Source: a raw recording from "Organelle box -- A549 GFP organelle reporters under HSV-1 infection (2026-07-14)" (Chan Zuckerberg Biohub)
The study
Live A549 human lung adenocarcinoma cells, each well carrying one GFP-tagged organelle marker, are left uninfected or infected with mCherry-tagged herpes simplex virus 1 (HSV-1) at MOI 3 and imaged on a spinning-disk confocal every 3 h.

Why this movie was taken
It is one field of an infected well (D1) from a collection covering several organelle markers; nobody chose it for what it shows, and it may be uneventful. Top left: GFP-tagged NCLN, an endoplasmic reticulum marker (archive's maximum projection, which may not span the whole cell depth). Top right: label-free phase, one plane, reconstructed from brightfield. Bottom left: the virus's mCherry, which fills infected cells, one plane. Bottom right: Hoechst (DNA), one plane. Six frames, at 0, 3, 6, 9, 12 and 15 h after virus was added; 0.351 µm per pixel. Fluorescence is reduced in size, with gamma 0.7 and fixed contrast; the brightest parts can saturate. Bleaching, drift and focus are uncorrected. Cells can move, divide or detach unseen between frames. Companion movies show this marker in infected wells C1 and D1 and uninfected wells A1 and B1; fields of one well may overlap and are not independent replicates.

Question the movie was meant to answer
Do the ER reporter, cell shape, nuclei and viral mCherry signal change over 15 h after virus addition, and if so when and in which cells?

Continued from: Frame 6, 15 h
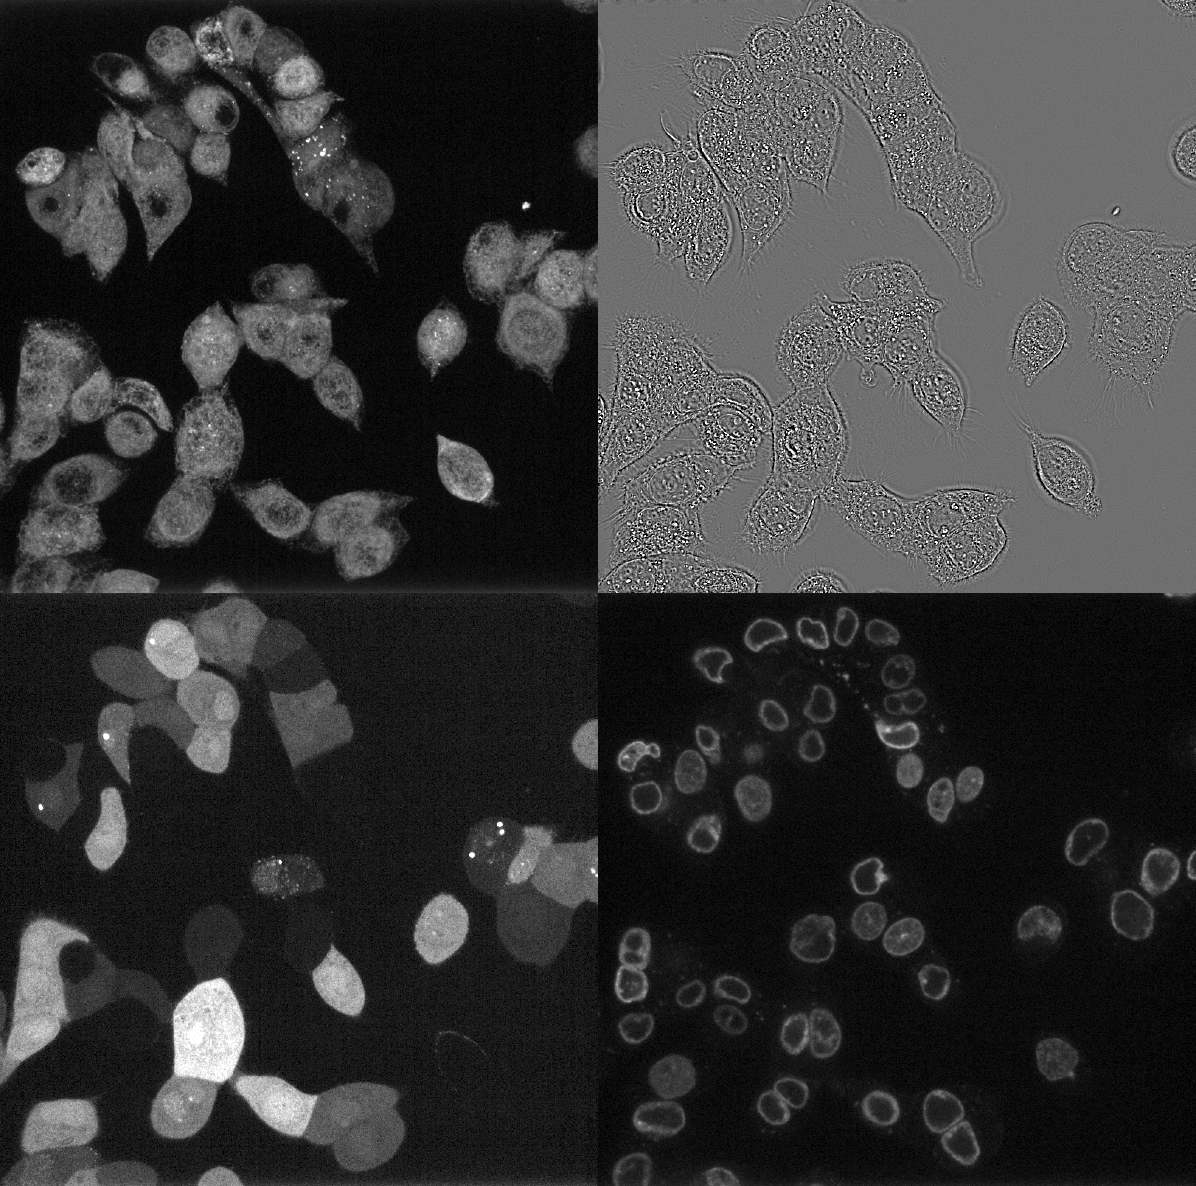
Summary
HSV-1 expresses and replicates its genome in the nucleus and makes its glycoproteins on the ER, where NCLN resides. At 0 h these A549 cells formed a flat sheet with a spread NCLN network, mostly textured nuclei and no detectable mCherry. By 3 h two cells were faintly positive, while many dark cells had already pulled in their margins. Viral expression then rose unevenly, to about fourteen positive cells at 6 h, just over twenty at 9 h, nearly thirty at 12 h and about thirty-five at 15 h, while early positives kept brightening. From 6 h, Hoechst moved to the nuclear rim in a growing number of cells, as expected if replication compartments displace host chromatin (PMC6832731). The sheet split into clusters of compact or tapered cells, although some cells re-spread or lengthened. NCLN dimmed and became grainier or patchier in some cells but persisted even in the brightest. Nuclear number stayed near 40 to 45 with no obvious mitosis, whereas nuclei increased in uninfected fields. Most cells stayed attached, so 15 h captures active infection more than cell destruction.

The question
Yes for virus, nuclei and shape; less clearly for the ER. Viral mCherry rises from two cells at 3 h to about three quarters of nuclei at 15 h. Rim-bright chromatin appears from 6 h and by 15 h marks about two thirds of positive nuclei, about one in ten dark ones and 0 to 6% in three uninfected fields. The cell-covered area shrinks by about 44% over 15 h; two other infected fields also shrink, while uninfected fields spread by 26 to 39%. Contraction is thus associated with infected wells, but it starts by 3 h in reporter-dark cells, so infection of each contracting cell is not shown. NCLN over the cells dims by about 36%, against 10 to 22% in uninfected fields, and its nuclear shadow fills in, while in the two uninfected fields measured the shadow deepens. Dark and positive cells dim alike, and thickness, projection and bleaching contribute, so this is not evidence of ER loss. Three-hour gaps and delayed reporter signal leave individual infection times uncertain.

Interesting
1. Chromatin reorganization can precede visible mCherry. A small oval beside the sheet had a hollow nucleus at 6 h, with mCherry at background, and was clearly positive at 9 h. Later, a small dark cell at the upper left gained a lobed, rim-bright nucleus, where unrelated stress is as likely. Moderate to high confidence for the oval. Test by staining for ICP4 and ICP8 after live imaging, with viral DNA synthesis blocked in parallel.

2. Some mCherry speckles lie inside the ring of displaced DNA, in a mid-field cell (9–15 h) and a right-hand cell (12 h), whose later large spots sit mostly at or inside the rim. Nuclear assemblies of a viral fusion protein are possible; fluorescent tags on the capsid protein VP26 can aggregate in nuclei (PMC3432071), but this virus's tagged protein is not stated. Moderate confidence in the place, low in the identity. Test with z-stacks and capsid and lamin staining.

3. The free teardrop and the lower-left oval keep dark interiors and filled nuclei, the oval despite positive neighbours. From 12 h dotted mCherry outlines the teardrop's surface, perhaps adsorbed virus or debris, so it may be exposed without expressing. They may be uninfected, delayed or restricting the virus; low confidence. Test with longer imaging, then viral genome FISH, surface glycoprotein and interferon-response staining.

